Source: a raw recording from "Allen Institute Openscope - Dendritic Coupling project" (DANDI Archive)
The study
Awake, head-fixed mice, free to run on a wheel, were habituated to Gabor-patch sequences and natural movies whose patterns were violated in later sessions. The collection was made to ask whether coupling between apical dendrites and cell bodies depends on how well visual input matches predictions.

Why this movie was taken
It is one recording of many, not chosen for what it shows. Female mouse 655580 (Rbp4-Cre;Camk2a-tTA;Ai93, 109 days), posteromedial visual area. Layer 5 pyramidal neurons express GCaMP6f (brighter when calcium rises). Two-photon planes were recorded simultaneously: left, nominal depth 12 µm, aimed at apical dendrites; right, 355 µm, aimed at cell bodies. Bright cells can ghost at the same spot in the other panel. Gabor sequences run throughout: four 0.3 s images, then 0.3 s blank, repeating every 1.5 s. Surprise sequences: 7.8-12.0 and 27.3-33.0 s. Recorded running speed is 0 throughout. The clip is a 50.12 s excerpt, 160 frames, about 0.32 s apart, each averaging 3 raw frames (9.5 Hz), so single images within a sequence are barely resolved. The authors motion-corrected and denoised it; contrast is fixed, set separately per panel, gamma 0.7. Scale not recorded; the picture may be rotated or mirrored.

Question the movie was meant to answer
How does calcium activity in the dendritic and somatic planes behave during regular and surprise sequences, and are the two related?

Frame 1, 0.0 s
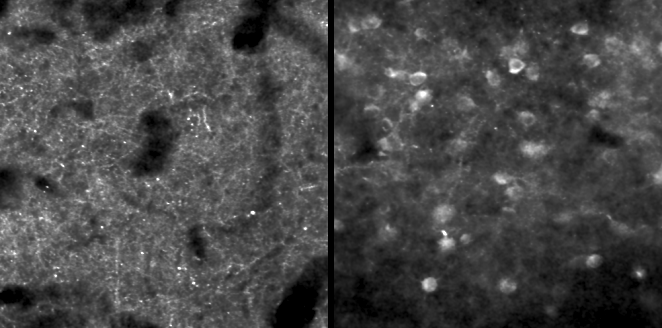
Layer 5 pyramidal neurons bridge the depth of the cortex: each soma sends an apical dendrite toward the pia, where it branches into a tuft. From other work, tufts in superficial cortex receive much of their input from higher areas and thalamus, while basal dendrites near the soma collect more local and feedforward drive. Somatic spikes can propagate back into the tuft, and strong tuft input can trigger dendritic calcium spikes that promote burst firing. The experiment asks whether violating a learned Gabor sequence changes the traffic between these compartments.

In the superficial plane, GCaMP6f fills a dense mesh of thin processes and bright points, probably tuft branches cut along or across their length; unlabelled blood vessels leave the dark gaps. In the deeper plane, several somata are rings around dark nuclei, as expected of an indicator kept out of the nucleus. Others look filled, either because the plane grazes them or because indicator has entered the nucleus.

The mouse is still and the sequences are regular. Several diffuse, filled somata and a cluster of short branches beside the central vessel stand out and may already be active, but one frame cannot separate activity from strong expression. No tuft can be traced to its soma here, so any coupling must be judged from timing.

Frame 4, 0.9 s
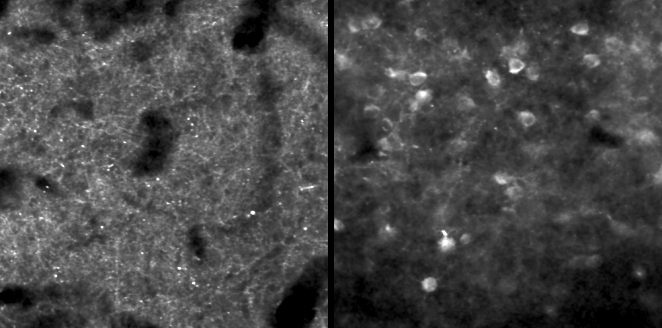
Layer 5 cells are firing in a sparse, staggered way during regular sequences. Several somata lose calcium, some within one frame and others over about 0.6 s, while two somata in the upper part of the deeper plane brighten by 0.6 s and stay raised. Another, a compact cell in the lower half, flares at 0.3-0.6 s and has largely faded by 0.9 s. These changes fit GCaMP6f following brief spike bursts: calcium enters quickly with spiking, then is buffered and pumped out. Cells lying side by side change in opposite directions, which argues against focus drift and against one shared drive.

In the superficial plane, a few short branches that were bright at 0.0 s dim by 0.3 s, and by 0.9 s a different short segment has lit up, while the surrounding mesh holds steady. Calcium was therefore raised in single branches, through local input or back-propagating spikes. Both planes are active, but no dendrite-soma pairing is shown.

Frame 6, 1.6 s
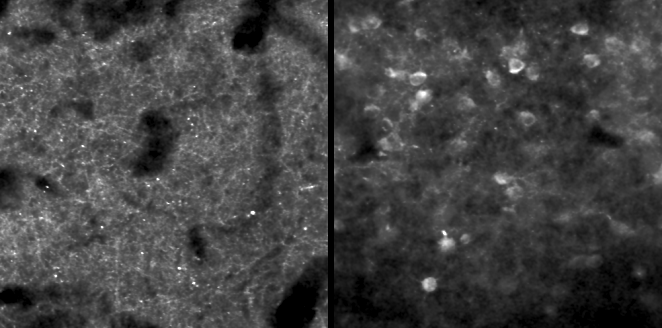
One layer 5 soma probably fires a short burst here, while several others recover from earlier activity. The soma at the outer end of the elongated dark vessel, near the edge of the deeper plane, starts to rise at 0.9 s, peaks at 1.3 s and has lost about two-thirds of its rise by 1.6 s. Such a quick rise and fall fits a brief calcium load that is rapidly buffered and cleared. Two somata in the upper half that were bright at 0.9 s lose calcium, as do dimmer cells lower down, while most other somata hold steady. Staggered, cell-by-cell activity therefore continues.

In the superficial plane, the segment already lit at 0.9 s and a second short branch follow the same course: both are rising at 0.9 s, peak at 1.3 s and have dimmed by 1.6 s. Neither lies at the flaring soma's matching position, so ghosting is unlikely. The shared time course could reflect back-propagating spikes, common input or chance: one coincidence at 0.3 s resolution cannot show that these dendrites belong to that cell.

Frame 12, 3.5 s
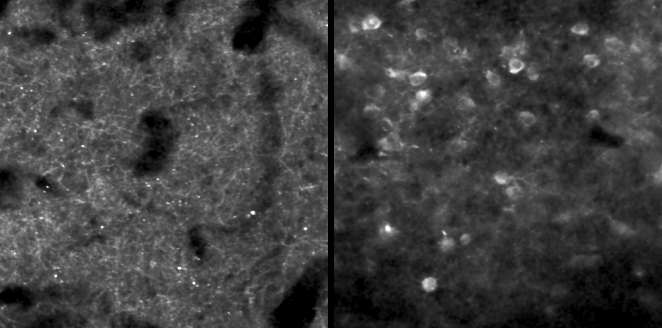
Layer 5 activity passes from one cell to another. The elongated soma low in the deeper plane and its attached process brighten together from 1.9 s and stay high through 2.2-2.5 s. The process has cleared by 3.2 s, while the soma is nearly back to starting level by 3.5 s. Shared calcium in soma and process fits spikes invading the proximal dendrite, with the thinner compartment clearing first. A soma near the upper edge then flares at 3.2 s and partly fades by 3.5 s, while the compact lower cell is still rising.

In the superficial plane, several separate short branches light up together at 2.5 s and mostly dim by 2.8 s. They may belong to one tuft carrying back-propagating or dendritic spikes, or to neurons sharing input. The segment that peaked at 1.3 s peaks again at 2.8 s and fades by 3.5 s, so branches do not all follow one time course. The soma that flared with it at 1.3 s rises only weakly this time, which weakens that pairing.

The 2.5 s event overlaps the elongated soma's high calcium, but the 3.2 s somatic flare has no obvious dendritic match. Pairing remains unproven during these regular sequences.

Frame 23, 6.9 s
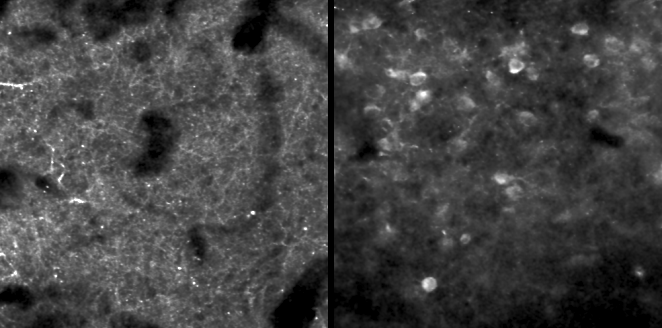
A layer 5 tuft probably undergoes a large calcium event at 6.9 s. Several separate branches around a small vessel, and others nearer the same edge of the superficial plane, become intensely bright together after a faint start at 6.6 s; none was raised at 6.3 s. Some were already faintly visible, so calcium rose in branches already in focus rather than tissue moving in. Such a widespread, synchronous rise suggests dendritic spikes or a back-propagating burst spreading through one tuft, its branches dipping in and out of the plane; in mouse V1, tuft signals are mostly of this widespread kind [PMC6974354]. Shared input to several tufts could look similar. A different group of branches, on the opposite side, lit up at 6.3-6.6 s and had faded by 6.9 s.

The compact lower cell loses calcium by 4.1 s, fires weakly at 5.0 s, flares again at 6.3 s and fades by 6.9 s, so it fires intermittently. A small soma in the lower corner peaks at 6.6 s, before the tuft. In the same frame as the tuft, a faint diffuse patch beside the round bright soma and a small elongated structure above it brighten. They could be parts of the parent cell, slightly out of focus.

The first surprise sequence has not begun, so strong dendritic events do not require it.

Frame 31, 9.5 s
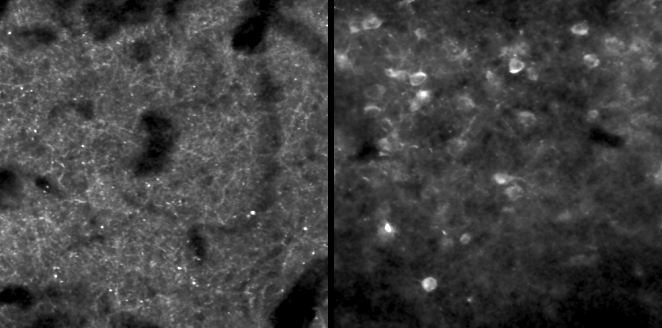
The layer 5 tuft branches clear their calcium load: those around the small vessel and near the edge of the superficial plane dim together by 7.3 s and are close to starting level by 7.9 s. A joint rise and joint fall strengthens the idea of one event shared across a tuft, although synchronous input to several tufts still fits. Most of this recovery precedes the surprise sequence at 7.8 s, so the surprise did not end the event.

The faint patch beside the round bright soma, which brightened with the tuft at 6.9 s, has also lost most of its rise by 7.3 s. It is a candidate partner, but one coincidence is weak evidence. The small lower-corner soma fades too, having peaked before the tuft.

During the first 1.7 s of surprise, the superficial plane shows no comparable event and most somata hold steady. A compact lower cell, the one that fired at 6.3 s, begins to brighten at 9.1 s and flares at 9.5 s without an obvious dendritic match. Its earlier activity during regular sequences means this flare need not be a surprise response.

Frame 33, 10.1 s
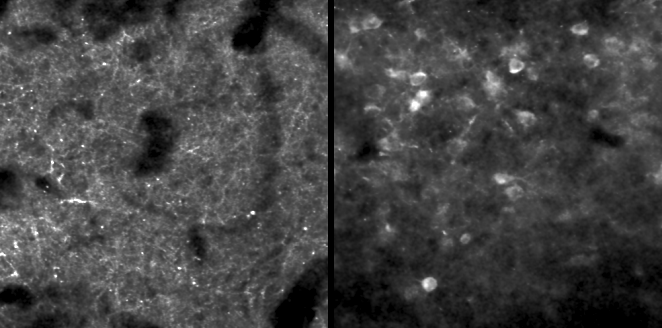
Probably the same layer 5 tuft that was active at 6.9 s has a second calcium event, about 2 s into the surprise. Branches beside the small vessel and near the adjacent edge of the superficial plane rise together at 9.8 s and remain high at 10.1 s. A recurring group favours one tuft carrying a dendritic spike or back-propagating burst, although repeated shared input remains possible. The match is not complete: one branch cut by the edge, bright at 6.9 s, stays dark, while branches near the central vessel join in, so more than one tuft may be involved. Because a similar event preceded the surprise, this one need not be caused by it.

In the deeper plane, the faint patch beside the round bright soma and the small elongated structure above it brighten again, as at 6.9 s. That repeat makes them the best candidate partners. A diffuse upper soma also surges, with thin processes radiating below it that are probably its own dendrites, so it is a second candidate.

Somatic activity stays staggered: the compact lower cell loses calcium from 9.5 s, while the lower of two touching upper cells peaks at 10.1 s.

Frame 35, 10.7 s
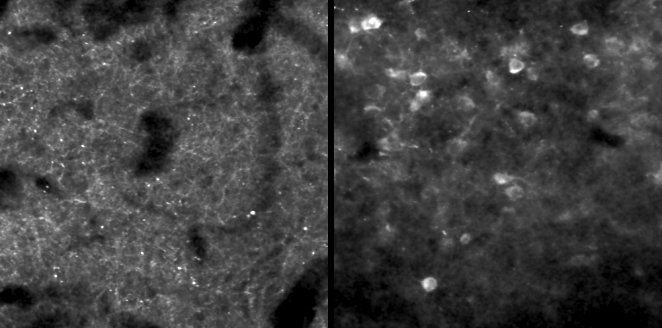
The layer 5 tuft has finished its second calcium event, and somatic activity has moved to other cells while the surprise sequence continues. The branches beside the small vessel and near the adjacent edge dim together, mostly by 10.4 s, with only faint traces left at 10.7 s. This repeats the joint rise and fall seen around 6.9 s, as expected if the same branches share one brief calcium load that is then buffered and pumped out.

In the deeper plane, the faint patch beside the round bright soma fades over the same frames, which keeps it a candidate partner. The lower of the two touching cells and its diffuse neighbour also lose calcium from their 10.1 s peak, while the upper touching cell stays bright. The oblique processes below the diffuse cell fade with it, as expected if they are its dendrites, but similar decay in several cells makes all of this weak evidence.

Another soma flares briefly at 10.4 s, then one near the upper edge brightens sharply at 10.7 s, probably firing a new burst. Neither has an obvious dendritic match, so the surprise is not producing a visible population-wide response.

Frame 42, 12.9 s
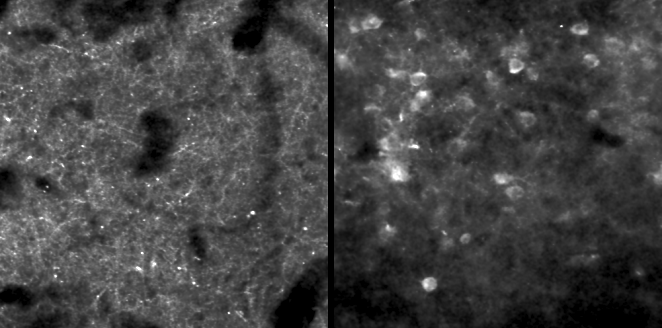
Layer 5 activity is sparse through the end of the surprise sequence, then picks up about 0.3 s after regular sequences resume at 12.0 s. The soma that flared at 10.4 s fires again at 11.7 s, still within the surprise. The pair near the upper edge loses calcium by 11.3 s and rises again at 12.3-12.6 s, together with the compact lower cell and a soma cut by the edge of the deeper plane. All three have lost most of it by 12.9 s. Such joint firing suggests a small group sharing input, though one episode could be chance.

A diffuse soma beside the smaller dark vessel starts to brighten at 12.6 s and surges at 12.9 s, together with two short neighbouring processes, which may be its own dendrites. In that same frame, branches scattered across the superficial plane light up, in places that do not match the somatic flare, so ghosting is unlikely. This is a strong coincidence between planes. A burst back-propagating into a broad tuft would fit the somatic lead, but shared input to several cells would too.

The return to the expected pattern may have contributed, but similar spontaneous-looking events occurred earlier, and one transition cannot establish it.

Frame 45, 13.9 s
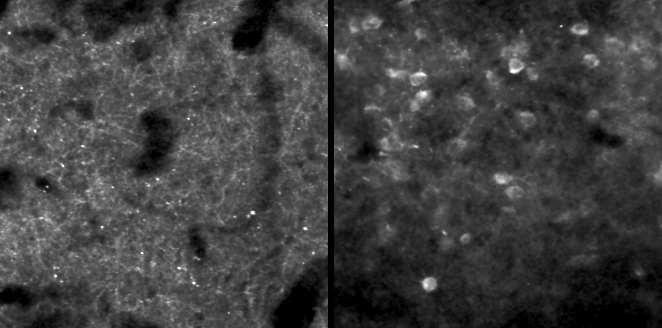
The layer 5 cells clear the calcium from the 12.9 s event without a new somatic flare as large, while regular sequences continue. The diffuse soma beside the dark vessel loses much of its calcium by 13.2 s and shows only a faint residue by 13.9 s, as expected after a brief burst. Its two neighbouring processes decay differently: the upper one has largely faded by 13.2 s, whereas the horizontal one stays bright then and dims later. Different dendrite diameters could explain this, but it weakens the idea that both belong to that soma.

In the superficial plane, some branches fade from 12.9 s, but others, including oblique segments near the central vessel, brighten further at 13.2 s. Nearly all have dimmed by 13.6 s. Branches that peak after the soma could reflect local dendritic spikes outlasting back-propagation, or separate tufts. The planes thus share an active episode, but its staggered peaks argue against treating all these branches as one cell's tuft.

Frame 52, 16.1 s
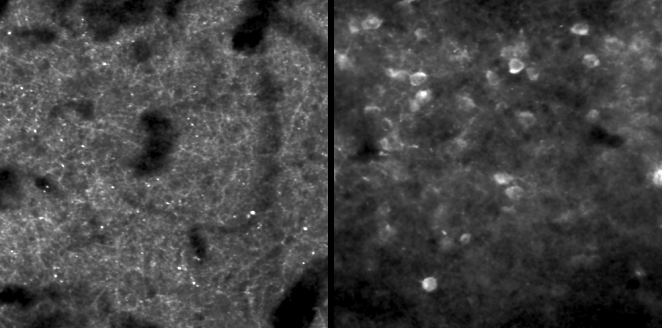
Layer 5 firing stays sparse and passes between cells, ending with a strong somatic burst that has no obvious tuft counterpart. The soma cut by the edge of the deeper plane, active at 12.3-12.6 s, starts to rise at 15.8 s and surges at 16.1 s while its neighbours hold steady. The accelerating rise fits several spikes adding calcium faster than it is cleared. The superficial plane shows no comparable widespread rise, perhaps because the tuft lies outside the field or the spikes did not load it strongly. In mouse V1, about 40% of somatic calcium events fade before reaching the tuft [PMC6974354].

Earlier, short branches near a small vessel, close to one side of the superficial plane, brighten together at 14.5 s and have mostly dimmed by 15.1 s. They are the same branches that lit together at 2.5 s, and lie beside, not on, those active at 6.9 and 9.8 s, so a second group recurs. The elongated soma that was active at 2.5 s stays quiet, which argues against it as their parent.

The small lower-corner soma flares at 14.8-15.1 s, as it did at 6.6 s, then the compact lower cell brightens weakly at 15.4 s; both fade within a frame. With regular sequences running throughout, each plane can be visibly active without the other.

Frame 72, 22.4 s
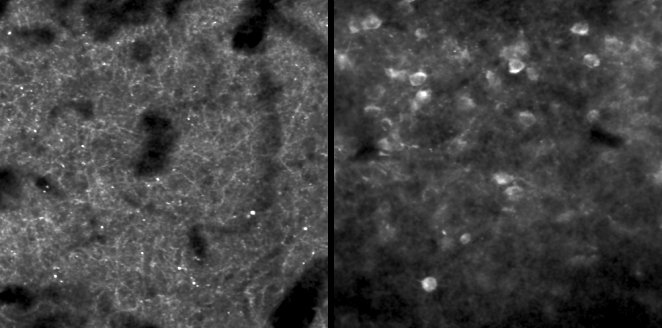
The edge-cut layer 5 soma probably fires two more bursts during regular sequences, then falls quiet. Its calcium has dropped by 17.0 s, peaks at 18.3 s, falls to a small residue by 18.9 s, peaks again at 19.5 s and is near baseline by 20.8 s. A rise after partial clearance needs new calcium entry, although slight tissue movement could alter how much of this cell lies within the field.

At 18.3 s the compact lower cell and the pair near the upper edge brighten too, and the upper pair rises again at 19.5-19.9 s. The three also fired together at 12.3-12.6 s, so they may share input, while most other somata hold steady. No widespread tuft event accompanies them in the superficial plane, so several somata can be active without a visible dendritic counterpart.

At 20.8-21.1 s the elongated soma low in the deeper plane and its thin process brighten and then fade within a second, the process peaking first and more strongly. So brief a rise fits dendritic calcium better than a slow focus shift. A few superficial branches brighten faintly at about the same time, a weak coincidence.

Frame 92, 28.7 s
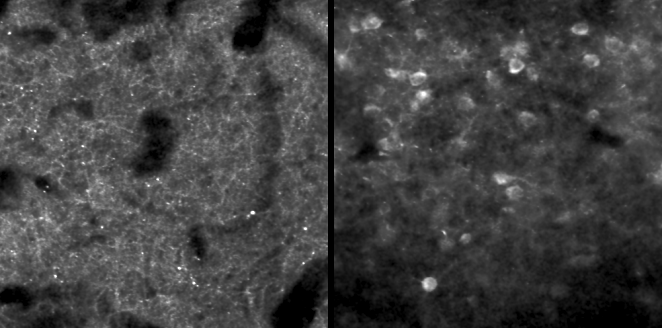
A layer 5 tuft probably undergoes a large calcium event during regular sequences, at 24.0-24.3 s, and no comparable rise accompanies the second surprise sequence from 27.3 s. Long, widely separated branches in the upper half of the superficial plane, along the central vessel and beside the large vessel light up together and are mostly dim by 24.6 s. Two somata near the upper edge of the deeper plane flare first, at 23.3-23.6 s. A diffuse soma in the lower half and one with an oblique process near the centre rise in the same two frames as the branches, making them better candidate partners, though shared input fits too.

The diffuse cell touching a bright ring-shaped soma, one of the earlier two, then flares much more strongly at 26.5-26.8 s, with thin processes around it that are probably its dendrites. Its ring-shaped neighbour stays steady, and about a quarter of its rise remains at 27.7 s. Several other cells brighten too, yet no widespread tuft event appears: a few superficial puncta lit at 25.8 s, before this flare, so it did not start them. A thin branch at 25.5-25.8 s coincides only with the compact lower cell.

From 27.7 to 28.7 s both planes are quiet.

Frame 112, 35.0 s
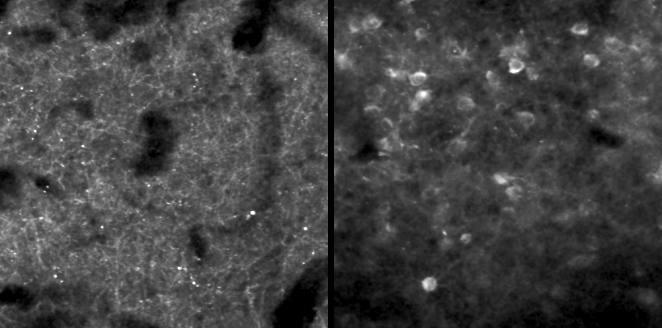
Layer 5 neurons stay sparsely active through most of the second surprise sequence, with brief calcium events rather than a population-wide response. At 30.3-30.6 s the pair near the upper edge, the edge-cut soma and a small soma near the lower edge flare together. A thin branch cut by the edge of the superficial plane follows, peaking at 30.9 s and nearly gone by 31.2 s. This branch also lit with the tuft group at 6.9 s, but now that group stays dark, so it probably belongs to another cell or carries a local event. At 31.5 s a separate set of branches around the central vessel lights for about one frame, with only a faint diffuse patch rising in the deeper plane.

Just after regular sequences resume at 33.0 s, a long thin branch lights at 33.1-33.4 s as a dim central soma rises. At 34.0 s the diffuse upper soma that surged with tuft branches at 10.1 s flares without them and has largely cleared by 34.4 s, which weakens that pairing. A dim lower-corner cell and a faint set of branches rise together at 34.4 s.

Similar events occur within regular sequences, so neither surprise sequence has visibly changed how the planes relate.

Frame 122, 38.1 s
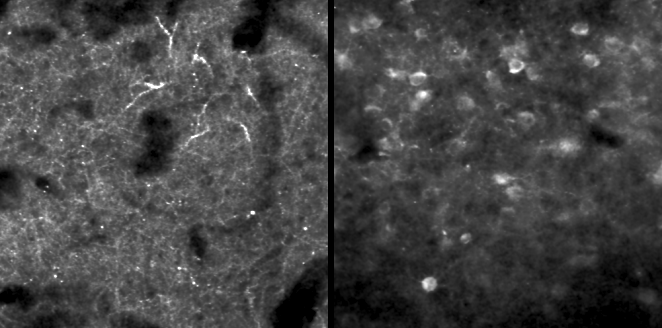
A layer 5 tuft probably undergoes a large calcium event at 38.1 s, together with a somatic burst. Branches from the central vessel to the nearby edge of the superficial plane light up at once, though quiet at 37.5 s. In the deeper plane a diffuse soma at the inner end of the elongated dark vessel flares in the same frame. It lies on the opposite side of the plane from the soma that surged at 12.9 s and has not visibly fired before, so this is a new pairing, not a repeat. Back-propagating spikes or a dendritic spike driving a burst would fit; input shared across cells still does too. The edge-cut soma was raised at 36.9-37.5 s and is back near baseline by 38.1 s, so it is a poor partner.

Earlier, a branch near the large corner vessel and a thin one beside the central vessel are bright at 35.6 s, as is the dim lower-corner cell, which peaks a frame later. All fade by 36.6 s. Parts of the same set rose faintly with the same cell at 34.4 s, so this pairing has repeated and is stronger for it.

Both episodes occur within regular sequences, so visible pairing between planes does not require surprise.

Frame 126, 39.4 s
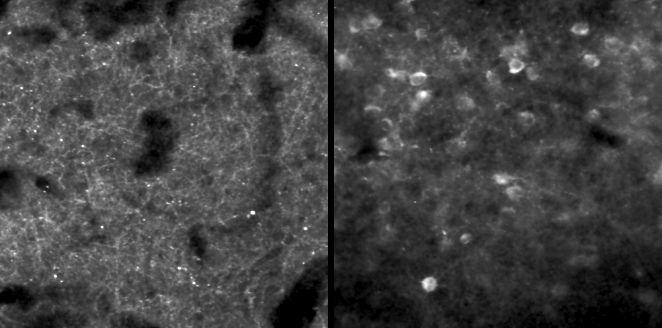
The layer 5 tuft clears its calcium as a unit, and its candidate soma follows slightly later. All the branches between the central vessel and the nearby edge are somewhat dimmer at 38.5 s, have lost nearly four-fifths of their rise by 38.8 s and show only faint traces by 39.1-39.4 s. Such a common decline over widely spaced branches strengthens the view of one event in one tuft, though synchronous input to several tufts could still produce it.

The diffuse soma at the inner end of the elongated vessel is slightly brighter still at 38.5 s, keeps more than half its rise at 38.8 s and about a quarter at 39.1 s, and is near baseline at 39.4 s. In mouse V1, calcium signals rise and decay more slowly in layer 5 somata than in their dendrites [PMC6974354], perhaps because thin dendrites have more membrane per volume, so this lag fits one cell; a few later spikes would too. At 12.9-13.2 s, when a different soma fired, some branches brightened further as it declined, so the lag is not universal and some of those branches may have belonged to other cells.

Most other somata hold steady during these regular sequences, so the shared episode stayed sparse.

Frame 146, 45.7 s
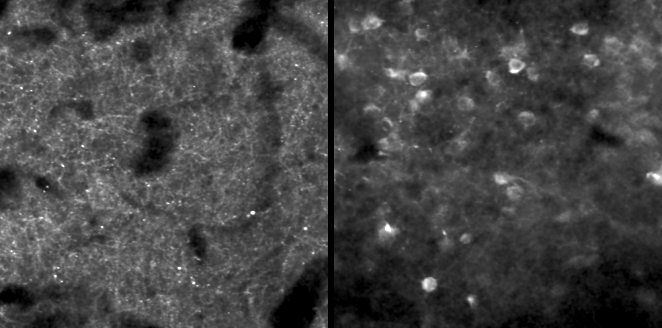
The layer 5 network shows its two planes active at different times during regular sequences. At 40.3-40.7 s scattered branches and puncta between the central vessel and the small vessel below it light up together, then are largely cleared by 41.0 s. This fits another brief tuft event, or input shared by several tufts. The diffuse soma that flared at 38.1 s does not fire. A dim cell low in the deeper plane rises and falls over the same frames, so it is a candidate partner, probably lying slightly out of focus.

From 45.4 to 45.7 s the reverse occurs: the compact lower cell, the edge-cut soma and a small soma near the lower edge flare, while the pair near the upper edge brightens weakly and no widespread tuft rise appears. The compact, edge-cut and upper cells were also raised together at 12.3-12.6 and 18.3 s, and the small lower soma fired with the edge-cut and upper cells at 30.3-30.6 s. These repeats make shared input to a small group more plausible. The small lower soma is not the lower-corner cell that fired at 6.6 s.

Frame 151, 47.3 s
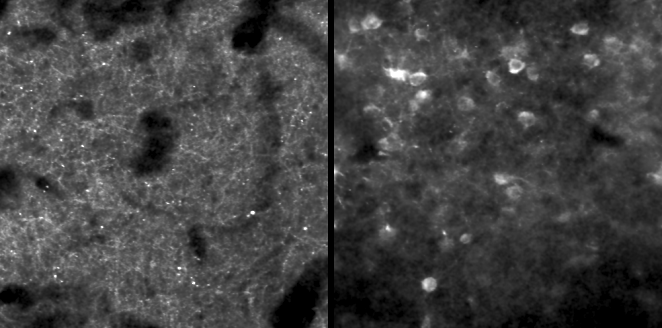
Layer 5 tuft branches light up just after the 45.7 s somatic flares, then firing moves to other somata during regular sequences. At 46.0 s a forked dendrite near one edge of the superficial plane brightens in both arms, along with a short segment near a bright punctum and a branch beside the central vessel. The fork stays bright at 46.3 s and is cleared by 47.0 s, whereas the vessel-side branch fades sooner. One calcium event probably spans the branch point, but the distant branches may belong to other tufts.

The soma at the outer end of the elongated vessel, which fired at 1.3 s, follows the fork closely: high at 46.0-46.3 s, falling at 46.7 s and nearly clear by 47.0 s. It is a better-timed candidate than the edge-cut soma, which was already high at 45.7 s and stays high until 46.7 s. Back-propagation or a dendritic spike in that cell would fit, but so would shared input, since several somata are active.

The upper-edge pair flares at 46.0 and again at 46.7 s, and the compact lower cell fires again by 46.7-47.0 s. Then a diffuse cell beside a different, steady ring-shaped soma surges at 47.0-47.3 s without a comparable new tuft event.

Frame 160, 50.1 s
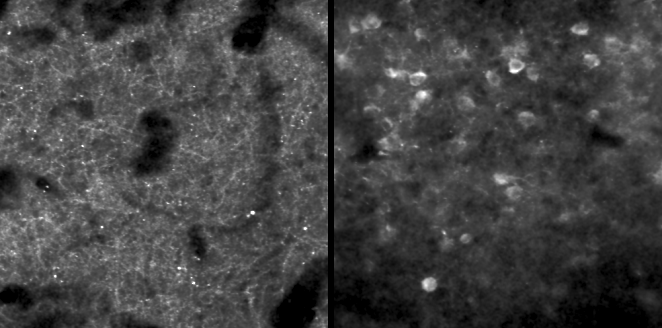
Layer 5 somata clear their calcium and start no new large burst after about 47.6 s, while a small spot in the superficial plane becomes active. The diffuse cell beside its steady ring-shaped neighbour has lost most of its signal by 47.6 s, and the compact lower cell and edge-cut soma are both back near baseline by 47.9 s. A star-shaped process or cell cut by the opposite edge, already rising at 47.3 s, peaks at 47.6 s and is nearly gone by 48.5 s.

In the superficial plane, a tight cluster of puncta brightens at 47.9 s, peaks at 48.2 s and then fades slowly, some puncta remaining raised at the end. No matching somatic flare suggests a ghost. The puncta could be spines or short lengths of one small arbor, or boutons of labelled axons; their slow fade may reflect repeated input or spikes. They follow the somatic flares of 47.0-47.6 s, but so local a response does not identify a partner.

Across the clip, some tuft and somatic events coincide, others do not, and neither visibly requires surprise. Coupling within single neurons would need traced cells and many repeats.

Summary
Layer 5 pyramidal neurons connect deep somata to superficial tufts through apical dendrites. GCaMP6f reports calcium that enters with somatic spikes, back-propagating spikes or dendritic spikes and is then cleared. Both compartments were sparsely active throughout. Several somata were already losing calcium as the clip began; after that, flares passed from cell to cell, usually fading within a second or so.

In the superficial plane, branches around a small vessel rose together at 6.9 s, during regular sequences, and largely the same group rose at 9.8 s, during surprise. Each time a faint deep patch and a small elongated structure brightened with them. At 12.9 s a diffuse soma beside the smaller vessel surged as scattered branches lit up. Large branch events followed at 24.0 s, with two somata matching in time, and at 38.1 s, with a different soma beside the elongated vessel; the 38.1 s branches faded as a unit. A forked dendrite at 46.0-46.3 s matched one soma's flare. The edge-cut soma surged at 16.1 s without a visible tuft event, and branches flared at 31.5 s with only a faint deep patch. The last frame is nearly quiet.

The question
The movie answers partly. Both planes show brief, sparse events during regular sequences, and both remain active during surprise (9.1-11.7 and 30.3-31.5 s). Neither surprise sequence brings a visible population-wide rise: the active area in each plane was on average no larger than during regular sequences. Flares soon after regular sequences resume (12.3-12.9 and 33.1-34.4 s) are too few to attribute to the change.

The planes are related in time. After the first 2 s, the active areas of the two planes rise and fall together (correlation about 0.48 at zero lag, at most 0.33 after shifting one in time), and this is not explained by ghosting. The clearest coincidences are 9.8, 12.9, 24.0, 38.1 and 46.0 s. This could reflect coupling within neurons or input shared across them. Activity without a clear counterpart (16.1, 31.5 s) shows that visible pairing is not obligatory. In mouse V1, almost all tuft events appear in their own soma, whereas about 40% of somatic events fade before the tuft [PMC6974354], so unpaired branches here may belong to somata outside the deeper plane. Whether surprise alters coupling is unanswered: there are only two surprise periods, no traced cells and coarse timing.

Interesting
1. The same superficial branches activate repeatedly: one group at 6.9 and 9.8 s, and a neighbouring group at 2.5 and 14.5 s. One branch joined the first group at 6.9 s, was dark at 9.8 s and lit without it at 30.9 s. Each group may be one tuft, with the odd branch from another cell, or a branch may act locally. I am confident in the recurrence, less in single tufts. Sparse labelling with a traced stack and faster imaging would test this.

2. The edge-cut soma, the upper-edge pair and the compact lower cell fired together at 12.3-12.6, 18.3 and 45.7-47.0 s, and the first two also at 30.6 s, more often than time-shifted comparisons predict. They may share input or connect to one another. Confidence is moderate for the co-activity and low for its cause; longer recordings and paired patching would test it.

3. After 38.1 s the branches clear before the candidate soma, whereas at 13.2 s some branches brighten further while another soma declines. Somatic signals are generally slower than dendritic ones, with other cells' branches perhaps active at 13.2 s; local dendritic spikes could also explain the difference. Confidence is moderate for the lag and low for its cause. Imaging traced dendrites while patching the soma would separate clearance from later spikes.

4. One filled, rounded soma in the lower half of the deeper plane stays bright from start to end. It may have indicator in its nucleus and altered calcium handling, or simply strong expression or steady firing. The constancy is clear; the cause is a guess. Calcium-insensitive excitation, targeted recording and later histology could distinguish these.

